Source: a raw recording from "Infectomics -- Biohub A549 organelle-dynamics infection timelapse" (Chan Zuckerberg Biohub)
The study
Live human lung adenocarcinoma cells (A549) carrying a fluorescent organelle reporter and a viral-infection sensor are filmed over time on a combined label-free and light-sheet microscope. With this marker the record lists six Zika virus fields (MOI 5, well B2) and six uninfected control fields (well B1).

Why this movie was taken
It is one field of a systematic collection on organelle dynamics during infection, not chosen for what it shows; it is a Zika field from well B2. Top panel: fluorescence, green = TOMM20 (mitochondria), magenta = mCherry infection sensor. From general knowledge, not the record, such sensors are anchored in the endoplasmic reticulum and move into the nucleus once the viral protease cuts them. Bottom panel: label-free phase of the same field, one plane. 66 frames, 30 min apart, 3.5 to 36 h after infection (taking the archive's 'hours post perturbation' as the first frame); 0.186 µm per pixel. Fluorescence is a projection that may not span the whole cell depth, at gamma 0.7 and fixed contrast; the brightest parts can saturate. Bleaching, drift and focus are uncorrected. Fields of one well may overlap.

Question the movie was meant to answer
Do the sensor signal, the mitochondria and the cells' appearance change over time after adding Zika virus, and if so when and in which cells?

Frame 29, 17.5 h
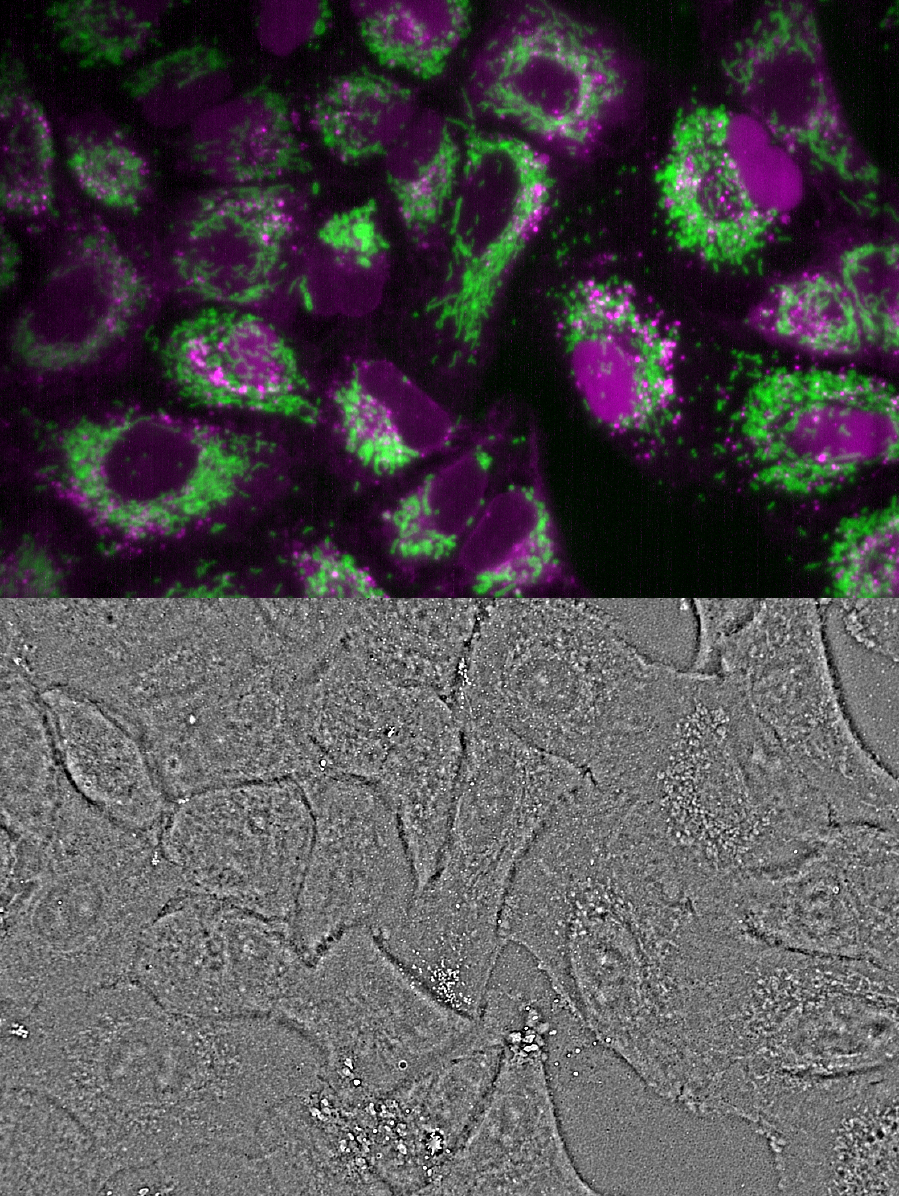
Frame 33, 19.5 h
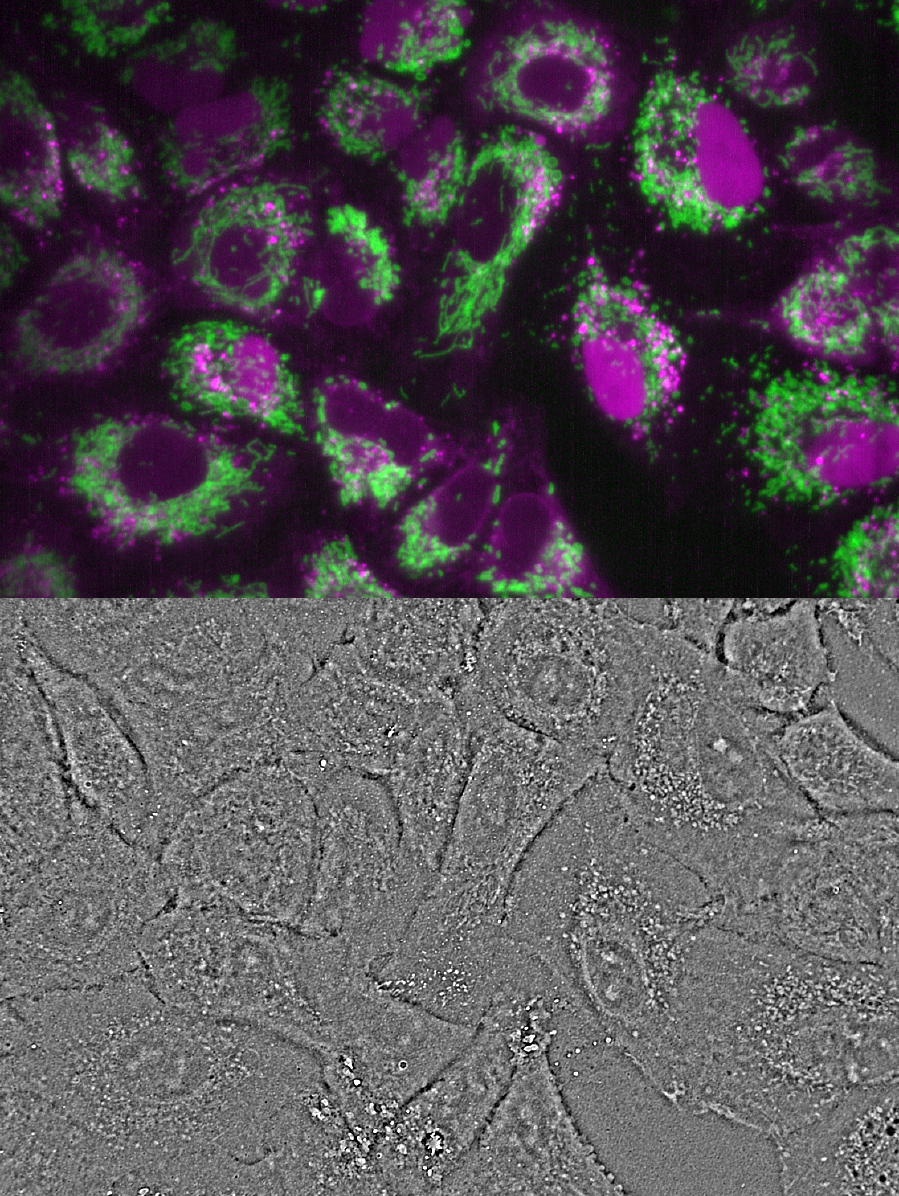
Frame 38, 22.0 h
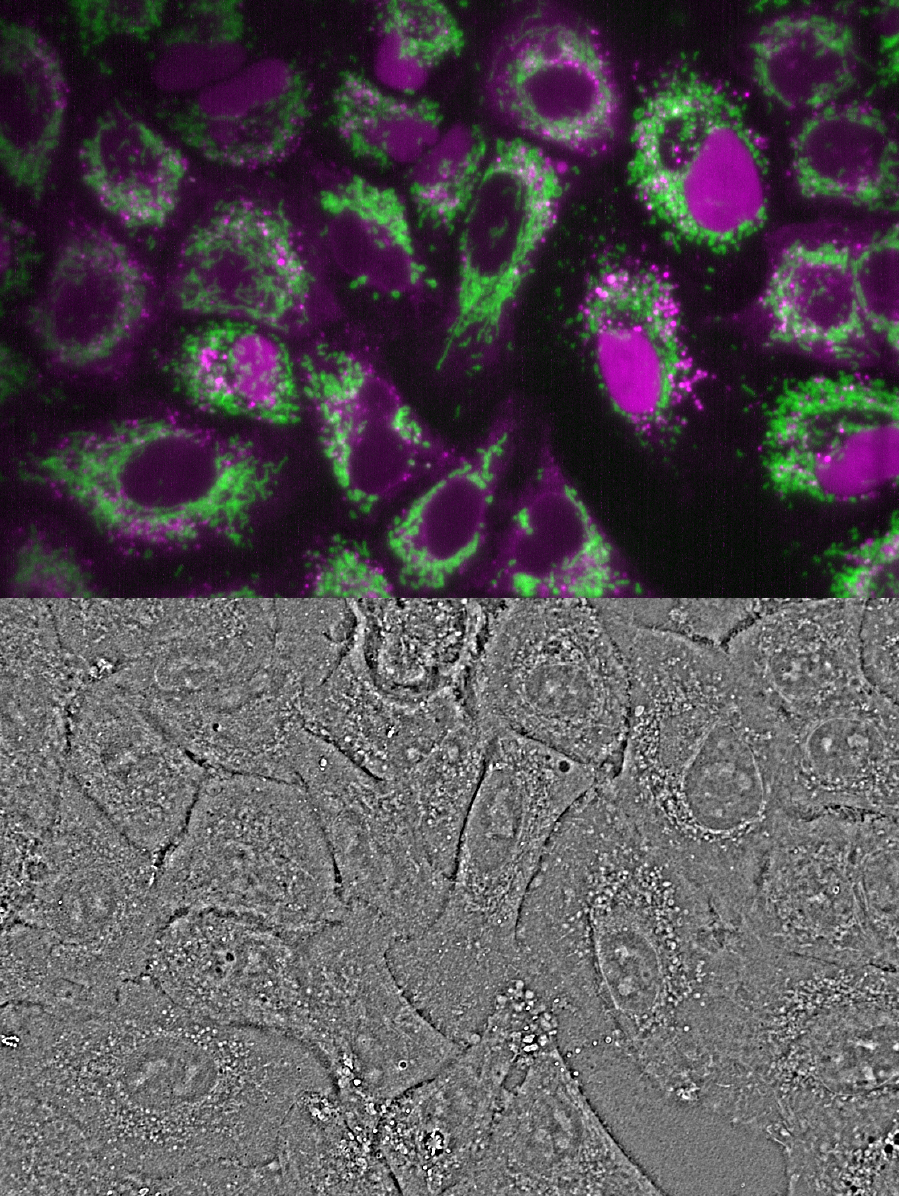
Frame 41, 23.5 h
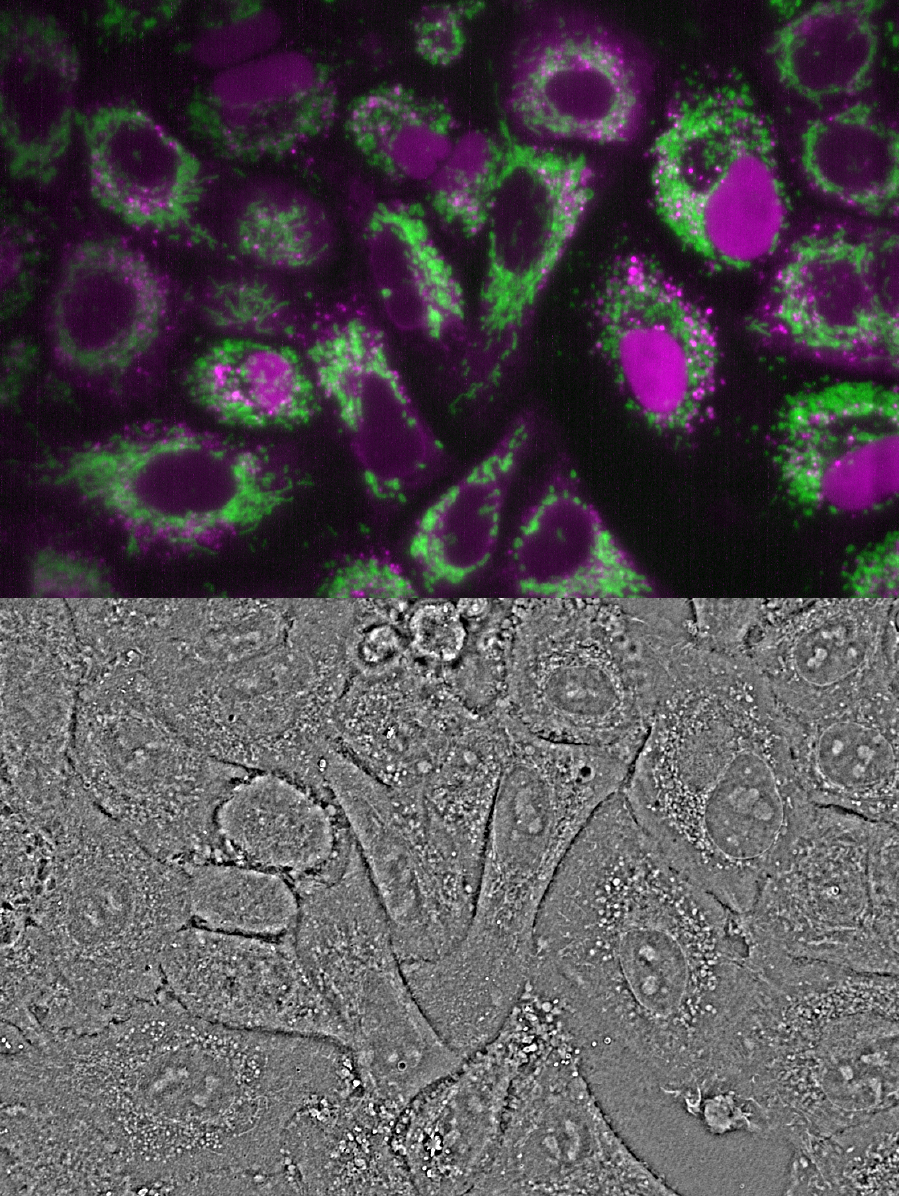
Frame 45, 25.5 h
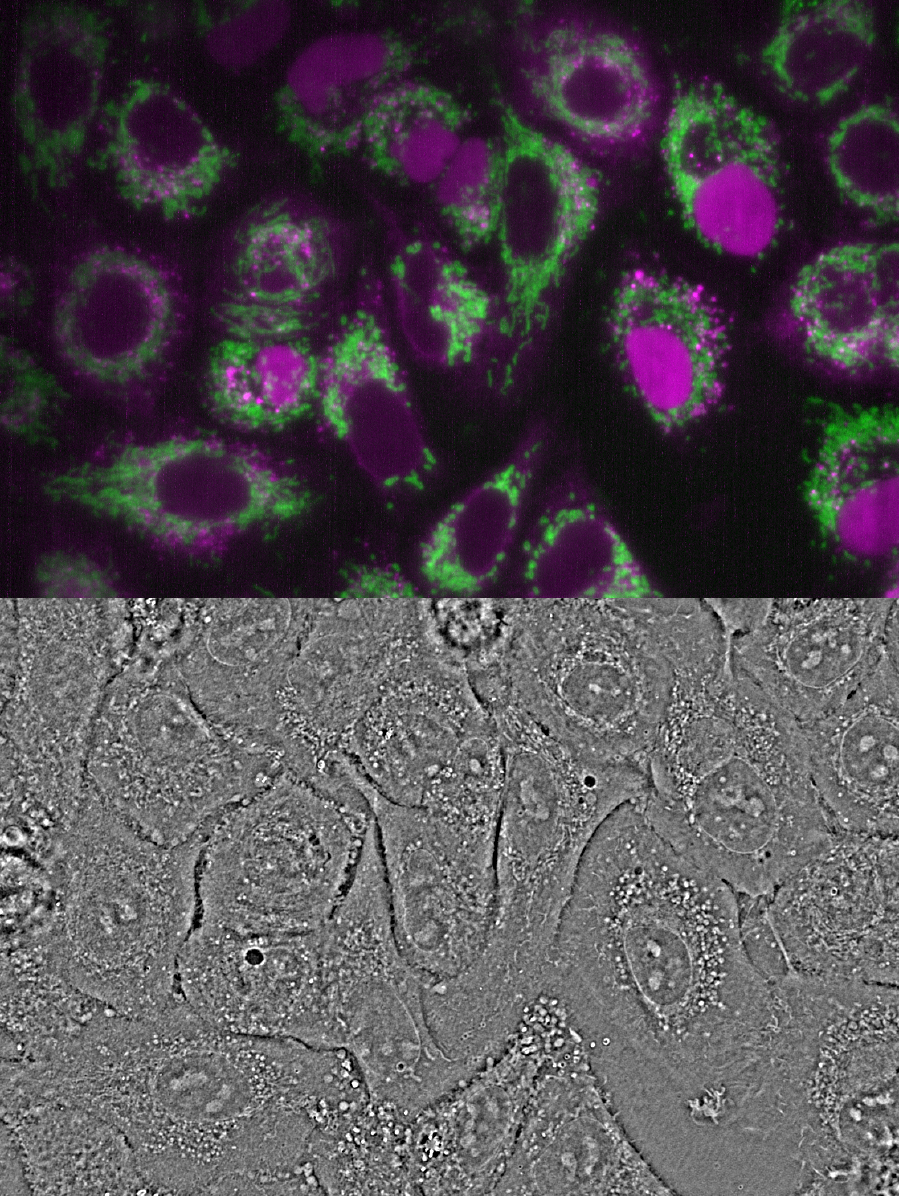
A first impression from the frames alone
The mitochondria-poor pocket may begin near 17 h, together with the transient nuclear notch, hours before the notes date it. Frames: at about 17 to 18 h the crescent of mitochondria closes into a round mass with a dimmer centre, just as the adjoining nucleus is notched. The nucleus smooths by 19.5 h, but the dim centre remains and becomes the sharp pocket seen at 22 to 36 h. Onset would then fall roughly 6 to 7 h after nuclear mCherry began to rise. Inference: pocket formation and nuclear indentation may be one event, with a fixed delay after protease activity. The left and lower cells show their pockets later, so the delay may vary. A Golgi-centrosome zone is still possible.

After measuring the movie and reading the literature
Zika cell's mitochondria-poor pocket starts before 17 h
In one Zika-infected cell, a patch beside the nucleus was already thinning of mitochondria by about 14.5 hours and cleared further over the next day, which fits, but does not prove, the virus factory already described in print.

What could not be tested comes first. No ER, viral, Golgi or centrosome marker is available, and there is one well per condition, so what fills the pocket and what causes it is inference.

Zika virus gathers endoplasmic reticulum into a compartment beside the nucleus. The finding says a mitochondria-poor pocket in one infected A549 cell starts near 17 h together with a nuclear notch, at a fixed delay after the sensor.

The pocket is real in this cell. At 17-18 h the mitochondria close around a dim centre that persists and becomes the sharp pocket of 22-36 h. Phase shows a smooth zone there. But thinning is visible earlier: relative TOMM20 was 0.37 at 14.5 h and 0.29 at 15 h, then about 0.25 at 18 h and 0.1 at 31-33 h. The fall is not strictly smooth; the value rose again at 25-26.5 h and the measured area shrank at the end. A second profile dipped at 11-11.5 h, so onset is only bounded, at or before about 14.5 h. The projection may not span the cell, so part of the deepening could be mitochondria leaving the imaged depth.

Sensor signal leaves the neighbour's level at 10.5-11 h. The lag to thinning is 4 h or less; the reader's 6-7 h fits only the closed ring.

The notch is transient, but the nuclear face beside the mitochondria looked concave earlier, and at 17.5-18.5 h there were dents on the outer face too, towards a neighbour. Some inner concavity lasts to about 24 h. One shared event is not shown.

Similar pockets occur in both other Zika fields opened. In shuffled crops I called 8 of 36 infected and 1 of 35 control cell-frames clear; with doubtful calls, 15 and 5. Most infected cell-frames had none. The one clear control hole looks like a nuclear lobe. An automatic score found no difference, p=0.23, and failed its visual check.

Lags in four cells, by eye for all but the target, were 4 h or less, 3-6 h, 3-5 h and at least 6.5 h. A fixed delay is unsupported, but the variability rests on one cell.

The likeliest explanation is the published juxtanuclear viroplasm with its bean-shaped nucleus, in 23% of cells at 12 h and 79% at 24 h (PMC8699624). One paper reports mitochondria colocalising with West Nile vesicles instead (PMC13288479). What remains new is only the timing of mitochondrial thinning against a protease sensor in a few cells.

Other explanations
1. Golgi-centrosome zone: 15% as sole cause, about 35% as a contributor. For: mCherry puncta cluster there before depletion; published Zika compartments contain the centrosome and associate with Golgi. Against: clearing over many hours, and few clear pockets in controls (1 of 35). Untested, as no marker.
2. General mitochondrial fragmentation and cell shrinkage: 10%. Against: a bordered zone also seen in phase.
3. Projection or focus: about 10% for the deepening, under 5% for the pocket itself. The projection may not span the cell, so mitochondria above or below the zone could leave the imaged depth and make it look emptier. Phase is one plane and supports a real zone, but does not measure depth. Bleaching cannot make a local hole in a within-cell ratio. No repeated frames.
4. Nuclear lobe out of focus: under 5% for the target, since the pocket lacks the nuclear signal; likely for the one clear control hole.
5. Notch from neighbour crowding or movement: about 40%. For: outer dents at 17.5-18.5 h face a neighbour and go by 19 h. Untested.

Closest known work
Nearest: PMC8699624 (opened). In Zika-infected SNB19 cells the ER gathers into one large juxtanuclear viroplasm (23% of cells at 12 h, 79% at 24 h) and the nucleus is typically bean-shaped beside it; centrosome and Golgi are associated. Same: place, time window, concave nucleus. Differs: ER shown at fixed times; no mitochondria or protease sensor in the passages read.
PMC10754076 (opened): live super-resolution of Zika compartments, rising from 16 h and converging beside the nucleus by about 28 h; HeLa cells, ER marker. No mitochondrial exclusion in the passages read.
PMC13288479 (opened): Zika and West Nile vesicles cluster on one side of the nucleus in A549, Zika about 80% at 24 h. For West Nile it reports mitochondria condensed and colocalised with the vesicles at 30 h, which differs from depletion inside a pocket and counts against a simple equation of the two.
PMC13517270 (opened): Zika NS3 alone builds a similar structure.
PMC9640912 (opened): ER-anchored flavivirus protease reporter; nuclear signal from about 8 h in dengue, correlated with ER signal.
Left as new: only the live timing of TOMM20 depletion against a protease sensor, in one measured cell and three read by eye. Only passages around search words were read.

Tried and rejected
- Hole radius: picked gaps between cells.
- Near/far TOMM20 profile: used at 14.5-18.5 h; early values depend on a different edge definition and later ones miss the off-centre pocket. Its 0.48-0.50 at 11-11.5 h leaves an earlier onset possible.
- Nuclear masks before about 14.5 h leak into puncta; early concavity numbers discarded, so early concavity rests on eye.
- Automatic control comparison: no difference; contaminated, not used as evidence either way.
- Masked scoring: one scorer who had seen the movies; mitochondrial shape partly unmasks condition; some nuclear masks poor (5 infected and several control crops); cells recur.
- Only one control cell was followed through time, so persistence in controls is largely untested.
- Lags of other cells by eye; the other2 mid cell was already bright, no onset set.
- Not run: remaining fields, an aligned depletion map per cell, SEC61 movies (not available).

